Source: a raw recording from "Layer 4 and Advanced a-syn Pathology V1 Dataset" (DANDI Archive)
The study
Alpha-synuclein preformed fibrils, which seed Lewy-like aggregates, were injected into mouse primary visual cortex (V1). Neuronal calcium was then imaged there in vivo, in layer 4 at 3-6 months and, in a different mouse line, at an advanced stage of pathology.

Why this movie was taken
It is one of many runs collected to follow V1 activity after injection; nobody chose it for what it shows. It is a spontaneous activity run (spont01; no stimulus listed) in live Scnn1a-Cre:GCaMP8s mouse 1161 at 6 months. The file does not say whether this mouse got fibrils or was a control. GCaMP8s, mainly in layer 4 excitatory neurons, brightens when they fire; it does not label aggregates. Left: two-photon fluorescence, fixed contrast. Right: same field, rise above each pixel's 30th percentile in this clip (dF/F), black 0% to white +83%; fine speckle is noise, embossed edges are tissue motion. Imaged at 10 Hz, 4 raw frames averaged per movie frame (0.4 s apart), 150 frames, 0 to 59.6 s, cut from the middle of a 3000-frame run. Frames were rigidly aligned and smoothed; brief events are blurred in time. Bleaching is uncorrected. Scale not recorded; the picture may be rotated or mirrored.

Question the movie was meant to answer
Which labelled V1 cells, if any, change in calcium signal without a listed stimulus, when and where, and are any changes shared between cells?

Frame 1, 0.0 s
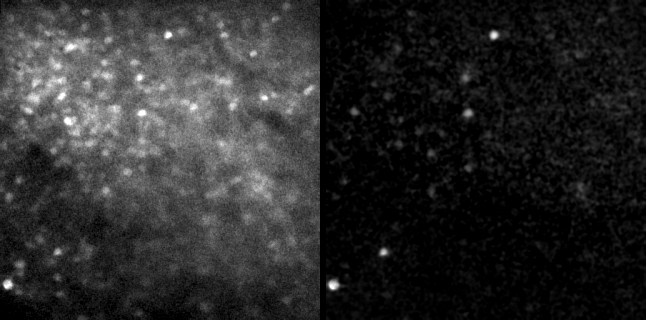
These are mainly layer 4 excitatory neurons of V1, the principal targets of visual thalamic input, which pass activity to other layers and excite one another through recurrent synapses. When such a neuron spikes, voltage-gated channels admit calcium, GCaMP8s binds it and brightens, then dims as pumps and exchangers clear the ion. Without a listed stimulus, firing would come from ongoing thalamic and recurrent drive, shaped by inhibition and arousal. The run asks how that drive is distributed among cells; in other work, alpha-synuclein aggregates can disturb synapses and excitability, but this mouse's treatment is unknown and aggregates are invisible here.

At this moment activity is sparse. About four scattered somata stand clearly above their own baselines, two of them in the sparsely labelled, dim region and two within or near the denser population, while a handful of others are weakly raised. Several equally bright somata in the dense cluster show almost no rise, so their brightness probably reflects indicator level or steady calcium rather than a current event. The dark bands are probably vessels or their shadows. A single frame cannot show whether the active cells began firing together or are merely caught at different stages of separate transients.

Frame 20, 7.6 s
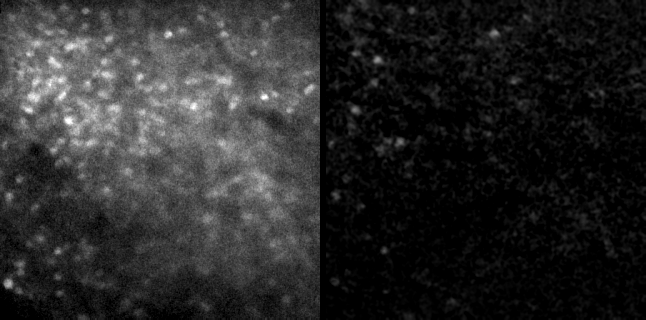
Activity shifts between small sets of neurons instead of rising across the population, and several cells stay on for seconds. The upper soma loses about half its rise in 2.4 s and keeps a weak one throughout, while the one at the edge of the dense cluster declines over about 3 s. Of the two dim-region cells, one falls by half within a second, holds to 4.0 s and then goes quiet; the other is strong again at 4.0 s and stays raised to about 7 s. In V1, GCaMP8s signals lose half their size in a median of 0.14 s after a stimulus ends (PMC10060165), so such long elevations probably mean repeated spiking rather than slow calcium clearance from one burst.

Meanwhile a few dense-cluster neurons are active with overlapping timing. One has been moderately raised since about 0.4 s, another builds to a peak at 6.4 s, and two neighbours rise between 6.4 and 7.2 s while it is still on. These offsets suggest partly independent recurrent or thalamic drive, though slower shared drive remains possible. The whole-field background also fluctuates, so small simultaneous changes, including the general dips at 3.2 and 5.2 s, are not good evidence of shared firing.

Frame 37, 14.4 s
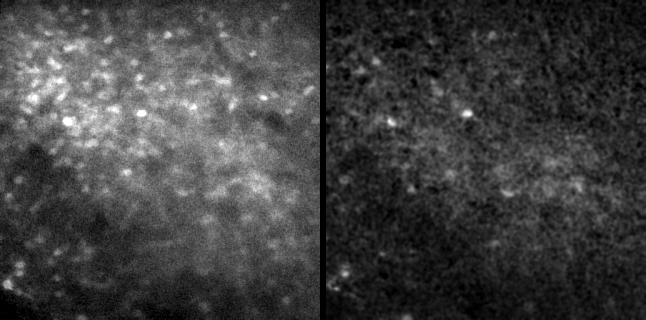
The circuit keeps a few dense-cluster neurons going while other cells fire briefly, and then a broader, possibly shared, rise begins. Three dense-cluster neurons stay moderately raised to about 10.4 s and fade only slowly afterwards; the field-wide dip at 11.2 s makes them look quieter than they are. An elongated dim-region cell peaks at 10.4 s and is mostly down by 11.2 s, as after a brief burst. At 11.6 s a neuron on the cluster's inner side and a distant one in the dim region switch on in the same frame, the distant one most strongly. The distant cell fades over the next 2 s, but the inner-side neuron holds its rise to 14.4 s, so a common start, if it was more than chance, did not set a common duration. Its neighbour rises only weakly, so the two are not tightly coupled.

At 14.4 s several scattered cells rise at once, among them the bright neuron in the dense cluster, with a diffuse increase across the middle of the field. That spread-out signal would fit calcium entering many dendrites and axons during a population event, perhaps linked to arousal. However, the frame is slightly smeared along one axis, so the tissue probably moved briefly; the diffuse rise needs to persist or recur before it counts as shared firing.

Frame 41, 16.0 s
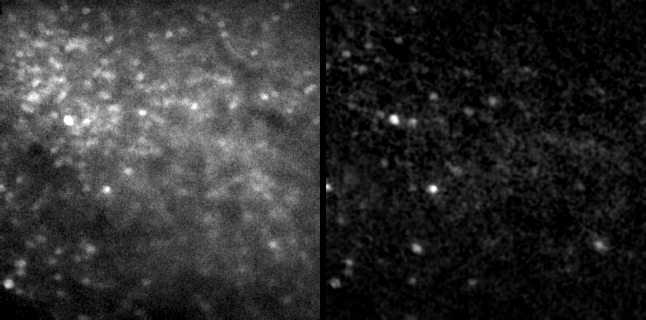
The network goes through an episode in which many more neurons are active, joining in steps rather than as one synchronous burst. The number clearly raised grows about threefold between 14.0 and 14.8 s. The neuron strongest at 14.4 s holds its rise to about 15.6 s before easing. Two upper dense-cluster cells and a corner cell of the dim region are raised by 14.8 s; several cluster neurons and a distant lower one stand out at 15.2 s. Then, at 15.6 s, three neurons lying far apart switch on within a single frame and stay on at 16.0 s: a soma bordering the dim region, one inside that region, and one cut by the edge of the field. Their distance from one another favours a common drive, perhaps from arousal or thalamus, over excitation spreading from cell to cell. The bright cluster neuron, raised since 14.4 s, strengthens further at 16.0 s.

The diffuse signal persists to 15.6 s, strengthening the case for neuropil activity, yet it drops across the field within 0.4 s while these somata stay bright. Sideways movement is far smaller than a soma, so it cannot explain their appearance; a slight change of focus could contribute.

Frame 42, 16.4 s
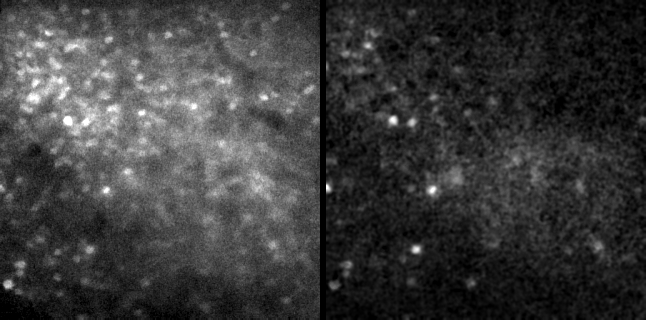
The active episode continues with a changed membership, while the neurons that switched on at 15.6 s hold or gain. The bright dense-cluster neuron stays near its peak as the cell right beside it, climbing since shortly before 16.0 s, brightens clearly, probably from new spikes 0.4 s or so behind its neighbour. The dim-region soma and the one cut by the field's edge also strengthen, and the one bordering the dim region holds its rise. The distant lower neuron has lost most of its 15.2 s peak and keeps only a weak rise. Recurrent excitation or a common input reaching threshold at different times could produce the pair's lag; one pairing cannot separate them.

The diffuse signal returns across the middle of the field, with soft patches wider than a soma. Neuropil calcium could do this, but a fall and return within 0.8 s could also be a slight change of focus or background. That weakens my earlier argument from its persistence; the compact somatic rises are the safer evidence.

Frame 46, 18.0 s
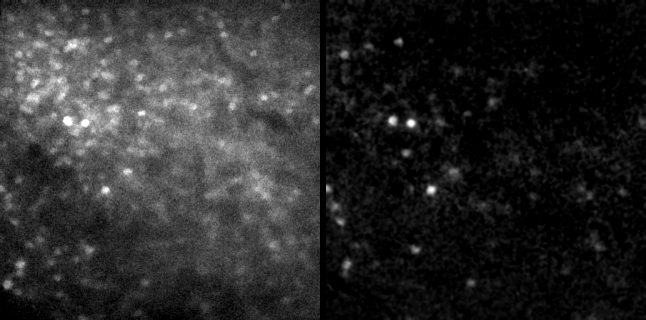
The active episode reaches its widest extent at about 16.8 s, when some 30 neurons are raised, and then narrows as a second group steps up. More dense-cluster cells join at 16.8 s, and at 17.2 s a cell below the bright pair, others deeper into the field and several along the dim region's edge are raised, while the dim-region soma that had strengthened fades partly. Most of these recruits weaken within 0.8 s, as expected after brief firing. The neuron bordering the dim region dips, then brightens by 17.6 s, probably from renewed spiking.

By 18.0 s the follower of the neighbouring pair jumps and becomes stronger than the leader, which stays high with little change. In the same two frames a cell below them, an upper-cluster cell, one near the edge of the dim region and one far below also rise. A step shared by cells so far apart points to common input rather than to excitation within the pair alone.

The diffuse signal collapses across the field as these somata brighten. Neuropil may have quieted, but so uniform a drop also fits a background change, so it cannot by itself mark the population event's end.

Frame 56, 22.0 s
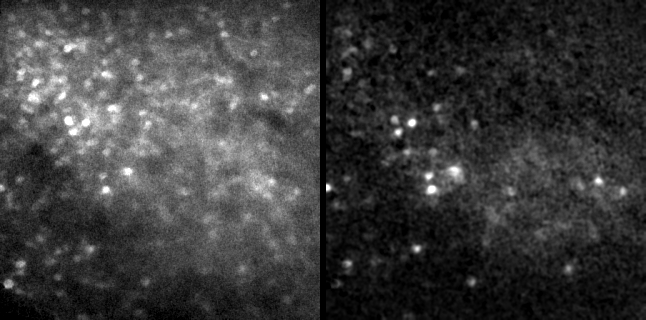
A widely scattered set of layer 4 neurons stays active together for several seconds, and then a second, more abrupt recruitment begins. The pair's follower, the neuron bordering the dim region, the soma cut by the field's edge, dim-region somata and the cell below the pair all remain raised through a field-wide dip at 18.4-19.2 s. That probably means continued spiking, since calcium from one burst should have cleared. A distant neuron joins them at 19.6 s, peaks at 20.4 s and keeps more than half its rise to 22.0 s. Because these cells switched on within a few seconds and lie across most of the field, their persistence looks shared, as slow arousal or thalamic drive could produce. A lasting slight change of focus is an alternative, though vessel outlines look the same. The pair's leader eases only modestly.

At 22.0 s about seven other cells brighten in one frame, including one beside the leader, two near the bordering neuron and one far across the field, with a diffuse rise mostly in the middle and lower field. Common thalamic or recurrent input could do this. However, some dim-region somata dim from 21.6 s, so focus may contribute; the new somata need to follow their own decays to confirm firing.

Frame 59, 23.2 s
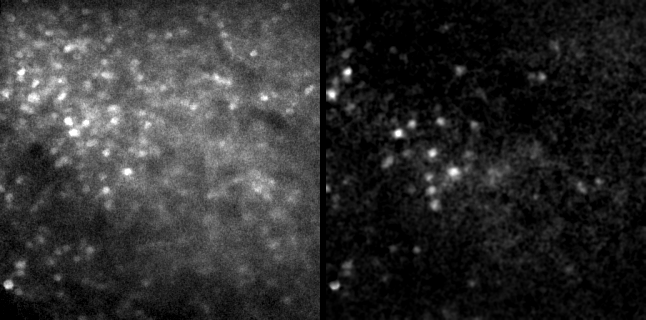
Activity passes from the long-lasting set of neurons to a new one, and recruitment peaks at 22.8 s with about 32 cells raised, the most so far. Between 22.0 and 23.2 s both members of the neighbouring pair, the neuron bordering the dim region and the soma cut by the field's edge lose between a third and nearly two thirds of their rise. Such a joint decline suggests that a drive they shared was withdrawn, or that inhibition grew.

The newly recruited cells behave differently from one another, which supports real firing. The one beside the leader stays strong and is now the brightest of that trio, probably through repeated spiking. Of the two near the bordering neuron, one loses a third of its rise at once and the other holds. The far one falls by half within 0.4 s, as the diffuse signal also drops, so its peak may have been exaggerated. Two neurons at the cluster's outer edge switch on about 0.4 s apart, one between the pair and the bordering neuron strengthens to 22.8 s, and two adjacent distant cells appear at 22.8 s, one of them already half faded by 23.2 s. The remaining diffuse patches in mid-field could be local neuropil activity.

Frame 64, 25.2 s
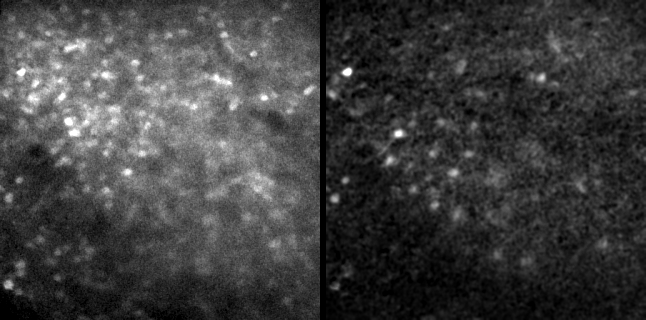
The long-lasting set finishes switching off while several newly recruited layer 4 neurons keep firing. The neuron bordering the dim region, active since 15.6 s, loses most of its rise by 24.8 s, and the pair's follower is down to about a third of its earlier level by 24.0 s. The cell beside the pair that came on at 22.0 s stays strong to 25.2 s, so it does not depend on those neighbours' activity. The cell between the pair and the bordering neuron fades from 23.6 s, probably as firing slows and calcium is cleared. About 22 cells are still raised at 25.2 s, so this second recruitment outlasts a single burst.

The two outer-edge neurons separate: one stays strong to 25.2 s while its partner fades after 24.0 s. Of the two adjacent distant cells, one stays raised while the other dims, then reappears at 24.4 s, perhaps with a new burst.

Two dim-region somata near the field edge appear at 24.8-25.2 s, and a thin line beside the strong cell could be one of its dendrites. The background rises widely at the same time and a slight focal shift could reveal such detail, so these late appearances are not yet evidence of a third shared event.

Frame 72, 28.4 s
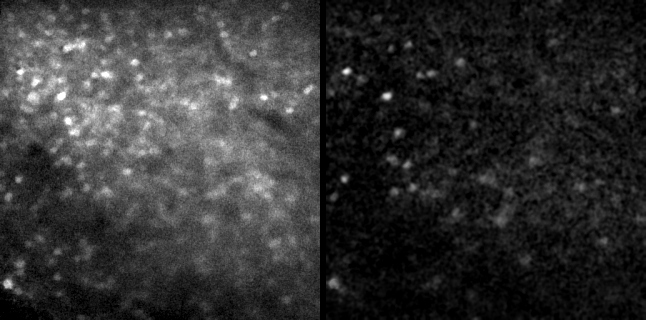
The circuit hands activity to a new set of neurons one at a time, and no third shared event develops. The cell beside the earlier pair, strong for about 4 s, loses roughly half its rise between 25.6 and 27.2 s, probably because its firing slows. As it declines, a dense-cluster cell near it steps up at 25.6 s, strengthens at 26.8 s and peaks at 28.0 s, probably through repeated spiking. That handover could reflect shifting recurrent excitation or inhibition, but may be chance.

Briefer responders are staggered: a far-edge cell near 26.4 s, a mid-field one at 26.8 s, then two upper-cluster neurons at about 27.2 and 28.0 s, each fading soon afterwards. The outer-edge neuron stays strong.

One of the dim-region somata I doubted remains raised and strengthens to 27.2 s while the diffuse signal wanes, which supports real firing. The thin line fades along with the declining cell, as a dendrite's calcium might, though refocusing could also remove it.

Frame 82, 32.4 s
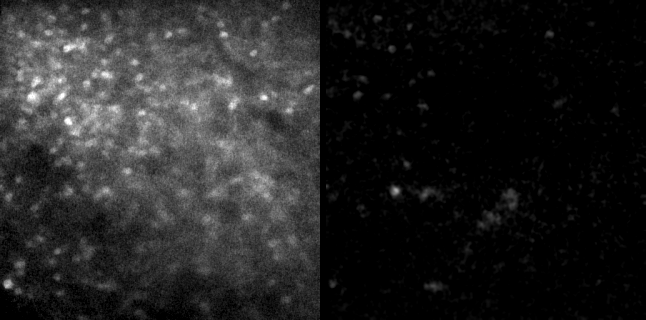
The strongest firing in the dense cluster winds down, leaving activity in a few cells around the dim region. The long-active outer-edge neuron and the dense-cluster cell that had built up since 25.6 s both weaken sharply by 29.2 s. They stay weak when the background recovers at 29.6 s, so their firing probably slowed and calcium was pumped out. Both fading together could reflect withdrawn common drive or added inhibition, but two cells are thin evidence.

Another neuron bordering the dim region, not the one active from 15.6 to 24 s, strengthens by 29.6 s and remains raised to 32.4 s, with a partial fade near 30.8 s, probably through repeated spiking. A dim-region corner neuron, already flickering, is strong at 30.8-31.6 s, then loses most of its rise within 0.8 s, as after a brief burst. An elongated patch nearby appears with it but outlasts it; it could be a process or an out-of-focus cell.

Mid-field patches survive the field-wide dip at 32.4 s, which favours local neuropil activity, though slow focal drift could also do this. The dip itself is too uniform to prove network silence.

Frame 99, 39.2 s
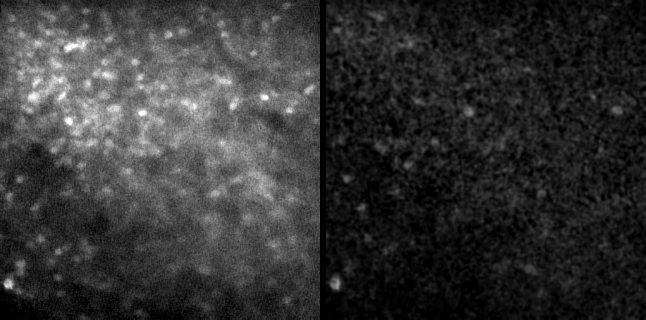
The layer 4 circuit recruits another small group, then relaxes into weak, scattered firing with one brief shared flash. At 33.2 s two neurons on the dense cluster's inner side switch on in the same frame, a third rises weakly, and the second bordering neuron reaches its peak. The weakest has faded by 34.8 s and another by 36.0 s, but one remains raised to 38.0 s, probably through repeated spiking. Brief shared input could start such a group, with each cell's excitability or inhibition setting its duration. The bordering neuron weakens from 33.6 s and is nearly quiet by 38.0 s.

At 38.8 s the dim-region corner neuron, two other cells around the dim region, one at the cluster's outer edge and one far across the field near the vessel-like band rise in a single frame. They are already weakening at 39.2 s. So short a rise in cells so far apart would fit a brief common input, and the corner cell's ring-like rise is what an indicator kept out of the nucleus would give. The mid-field patches fade into the background by 36.0 s, but the field-wide dip then hides weak activity, and the later broad recovery alone does not show shared firing.

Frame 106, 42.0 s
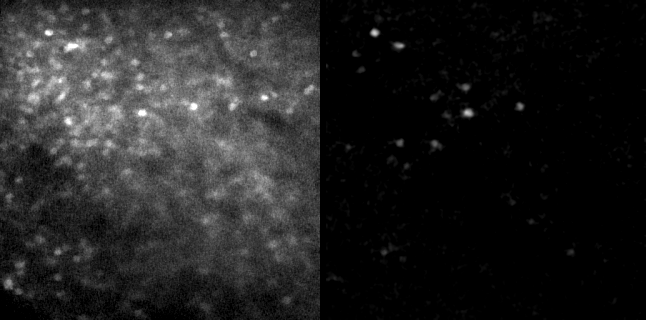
A compact group of layer 4 neurons begins firing almost together, the clearest local recruitment so far. Between 39.2 and 39.6 s, an upper dense-cluster neuron switches on strongly, with a weaker rise in its elongated neighbour and strong rises in two inner-side neurons, one already faintly raised. These somatic rises survive the field-wide dip at 40.0 s, so a background change cannot explain them. Common thalamic or recurrent input probably started them, though onset order within 0.4 s is unresolved.

Others join later: a cell beside the inner pair stands out by 40.0 s, one at the cluster's lower side by 40.8 s, and a mid-field neuron jumps at 41.2 s, then weakens. The upper neuron and the lower member of the inner pair remain raised at 42.0 s, probably through repeated spiking, while that pair's other cell fades.

The dim-region corner neuron is quiet again by 39.6 s, 0.8 s after it brightened, so it takes no part in this group; that course fits a brief burst.

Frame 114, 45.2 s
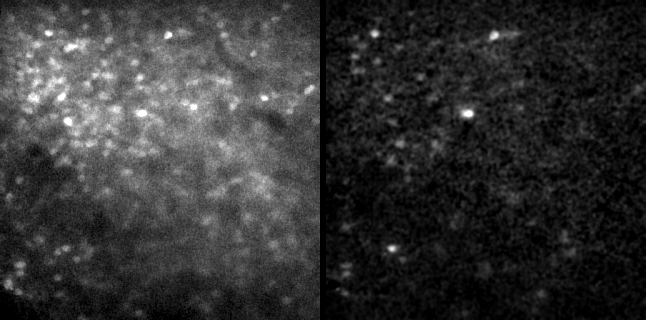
The shared recruitment resolves into lasting firing in two of its members, and then separate neurons switch on. The lower inner-pair cell stays raised through the dip at 42.4 s and strengthens at 44.8 s, when its partner is nearly quiet; the upper neuron also stays active. After about 5 s, renewed spiking explains this better than slow clearance. The elongated neighbour fades by 44.0 s and the mid-field neuron by 43.2 s, so a common start did not set a common duration. The lower-side cell brightens briefly at 43.2 s, perhaps from another burst.

An upper neuron beyond the dense cluster builds from a faint rise at 43.2 s to a strong one at 45.2 s, with a streak beside it that could be calcium in its dendrites, though displacement could contribute. A dim-region soma becomes strong by 44.8 s, after weak activity in the cell next to it. Such staggered onsets favour separate local drives. The broad background recovery does not show population firing.

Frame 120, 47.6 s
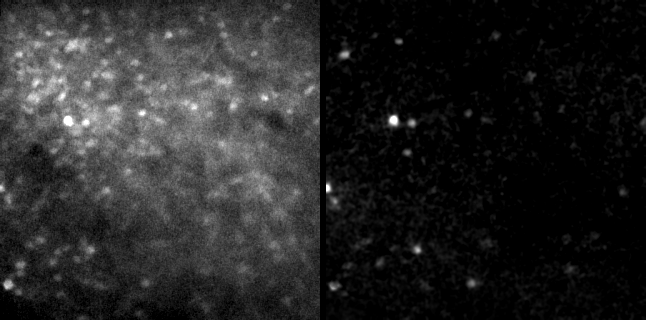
One set of layer 4 neurons switches off as the scattered set active at 15.6-23 s switches back on. At 46.4 s the pair's leader jumps to a strong rise, and in the same frame the soma cut by the field's edge and two dim-region somata brighten. They gain further at 46.8 s, when one far below and the cell below the pair join clearly. These are largely the same neurons as before, again lying far apart, which makes a recurring shared drive likely; arousal or thalamic input could supply it. The edge soma is not brought in by sideways movement, which is far smaller than the part of the cell in view, though a small return of focus to an earlier depth remains possible. The leader holds its level to 47.6 s through a field-wide dip, so it is probably spiking repeatedly. The follower builds gradually from 46.8 s. This leader-first order repeats the earlier one, but does not prove a connection.

Meanwhile the lower inner-pair cell fades over about 2 s, and the upper neuron beyond the cluster, the dim-region soma and a dense-cluster cell that had stayed moderately raised also decline between 46.0 and 47.6 s. Their firing probably stops and calcium is cleared, so the change looks like an exchange of active sets.

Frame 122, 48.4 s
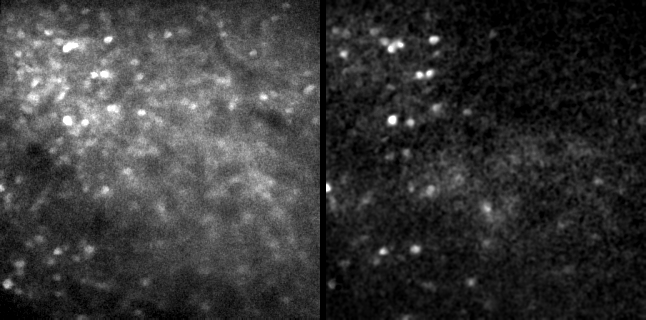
A new shared recruitment begins among the layer 4 neurons of the upper dense cluster, while the scattered set that returned at 46.4 s keeps firing. At 48.0 s a tight upper group, a separate neuron beyond it and two adjacent inner-side cells are already raised, and by 48.4 s all are strong. Rising together over two frames, they probably receive a common thalamic or recurrent input, with further spikes adding calcium. This group is mostly different from the one recruited near 39.6 s: only the elongated upper cell responds strongly in both, so the same part of the cluster can be engaged through different neurons.

The follower gains slightly, and the leader is too near the top of the display range to show a change, so the event appears to add to their activity instead of resetting it. A dim-region soma also switches on by 48.4 s, and mid-field cells rise more weakly, hinting at wider reach.

Diffuse signal returns at 48.0 s and concentrates in mid-field. Neuropil calcium could contribute, but refocusing could too; the upper somata stand out where the surrounding background is low, so they are safer evidence of firing.

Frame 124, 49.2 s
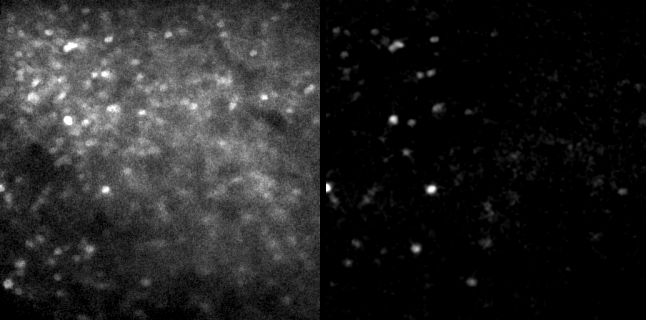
The upper group's shared burst is already ending as a neuron bordering the dim region starts firing strongly. The separate upper neuron and the two inner-side cells weaken by 48.8 s, before the field-wide dip at 49.2 s, so their firing probably was brief and calcium is being cleared. The tight upper group holds up better at 48.8 s; the dip exaggerates its later fade.

The bordering neuron, only weakly raised at 48.4 s, becomes one of the strongest cells by 48.8 s and stays so through the dip, which argues for real spiking. It is the same cell that fired with the scattered set at 15.6-23 s, and it now joins members of that set that have been on since 46.4 s. A drive shared with them, reaching its threshold later, is therefore likelier than recruitment by the upper burst, though recurrent excitation could have tipped it over. The leader also stays prominent, while its follower weakens more.

Of two raised dim-region somata, one almost disappears by 49.2 s while the other persists. The mid-field signal becomes patchy and then largely vanishes, so wider recruitment there remains doubtful.

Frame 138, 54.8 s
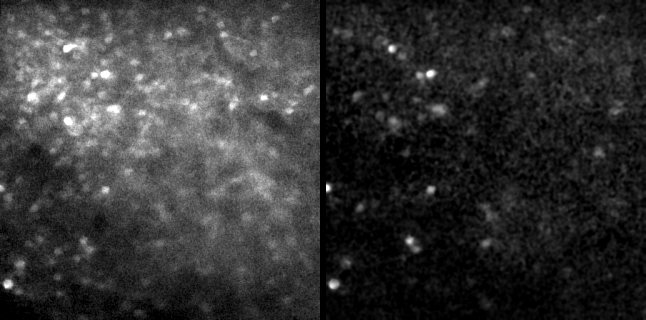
Firing in the layer 4 circuit becomes strong in an inner-side neuron, and later in an upper-cluster cell, while the scattered set slowly wanes. The inner-side neuron, nearly quiet at 50.0 s after the shared burst, is strongly raised by 51.2 s and stays so to 54.8 s, even through the dip at 52.8 s. It is probably spiking repeatedly, this time without re-engaging the whole upper group. Its adjacent partner follows later and less, from about 52.4 s to about half the display range at 54.8 s, so any shared input reaches them unequally.

The leader fades gradually from 49.2 s. The bordering neuron holds until 52.4 s, then declines over the rest of this interval but keeps more than half its rise at 54.8 s. The soma cut by the field's edge and a dim-region soma also stay raised throughout, so the set's shared drive, or some cells' own excitability, lasts more than 8 s.

By 54.0 s an upper-cluster cell, the dim-region corner neuron and a second dim-region soma beside the active one stand out. The corner cell's rise is now compact and persists to 54.8 s, which favours real firing, though the background recovers too and refocusing could exaggerate this apparent coincidence.

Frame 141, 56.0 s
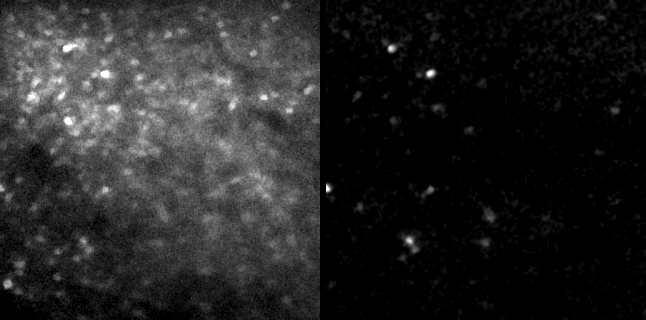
Firing in the layer 4 circuit contracts to a few persistent neurons, with one brief distant peak; the number of raised cells falls from about 19 to 11. The inner-side neuron and the upper-cluster cell stay strongly raised through the field-wide dip at 56.0 s, so both are probably still spiking repeatedly. The inner neuron's adjacent partner weakens by 55.6 s, before that dip, which again shows that neighbours with some shared input need not fire for equally long. The dim-region corner neuron also loses most of its rise by 55.6 s, as expected when a burst ends and calcium is cleared. One of the two adjacent dim-region somata remains strong while the other wanes along with the bordering neuron and the soma at the field's edge, as if the scattered set's drive were weakening.

A distant neuron near the vessel-like band, weakly raised since about 53 s, peaks at 55.6 s and loses half its rise by 56.0 s. The loss is measured against its own surroundings, so it is more than the field-wide dip and fits a brief burst.

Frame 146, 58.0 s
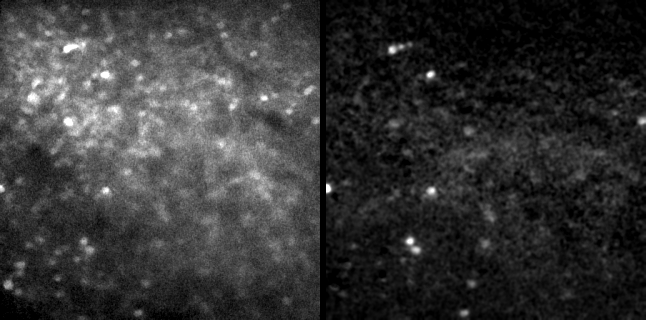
The scattered set of layer 4 neurons switches back on for a third time. The neuron bordering the dim region loses its weak rise by 57.2 s, then becomes strong and compact at 58.0 s. Over the same 0.8 s the soma cut by the field's edge brightens sharply, the weaker of the two adjacent dim-region somata builds again beside its steadily active partner, and the one far below strengthens. These cells lie far apart and have risen together before, so a returning shared drive is likelier than separate new bursts, with a small change of focus as the alternative.

The upper-cluster and inner-side neurons remain active. From 57.2 s a short, beaded extension brightens beside the upper-cluster cell. Part of it lies where an elongated cell fired near 39.6 s, so a neighbouring cell is at least as likely as a dendrite.

Two other cells appear at the field's edges, at 57.6 and 58.0 s. Sideways movement is too small to have brought them into view, so brief firing or refocusing is more likely. The mid-field diffuse band at 58.0 s could be neuropil activity or refocusing.

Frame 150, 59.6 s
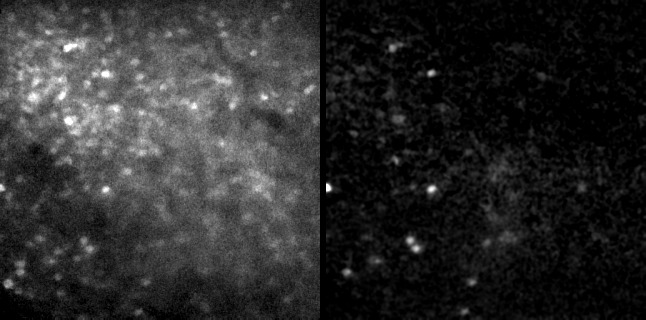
The scattered set stays on to the end of the clip and eases slightly together, while other firing narrows. The bordering neuron strengthens by 58.4 s and holds until 59.2 s before easing; the soma cut by the field's edge, the one far below and the adjacent dim-region pair are strong by 58.4-58.8 s and weaker at 59.6 s. So the rise at 58.0 s was a shared event for these cells, probably kept up by repeated spiking under a common drive, even though it did not spread through the dense cluster.

The upper-cluster cell loses much of its rise by 58.4 s, and its beaded extension fades with it. That would fit one cell and its dendrite, or two neighbours, clearing calcium together, though refocusing could also dim both. The diffuse band falls away in the same step, but the inner-side neuron only weakens gradually.

One field-edge soma at the lower border persists while the one at the opposite side fades by 58.8 s, about 1 s after it appeared, as after a brief burst. A dim-region corner cell becomes compact only at 59.6 s, still rising, so its fate is unknown.

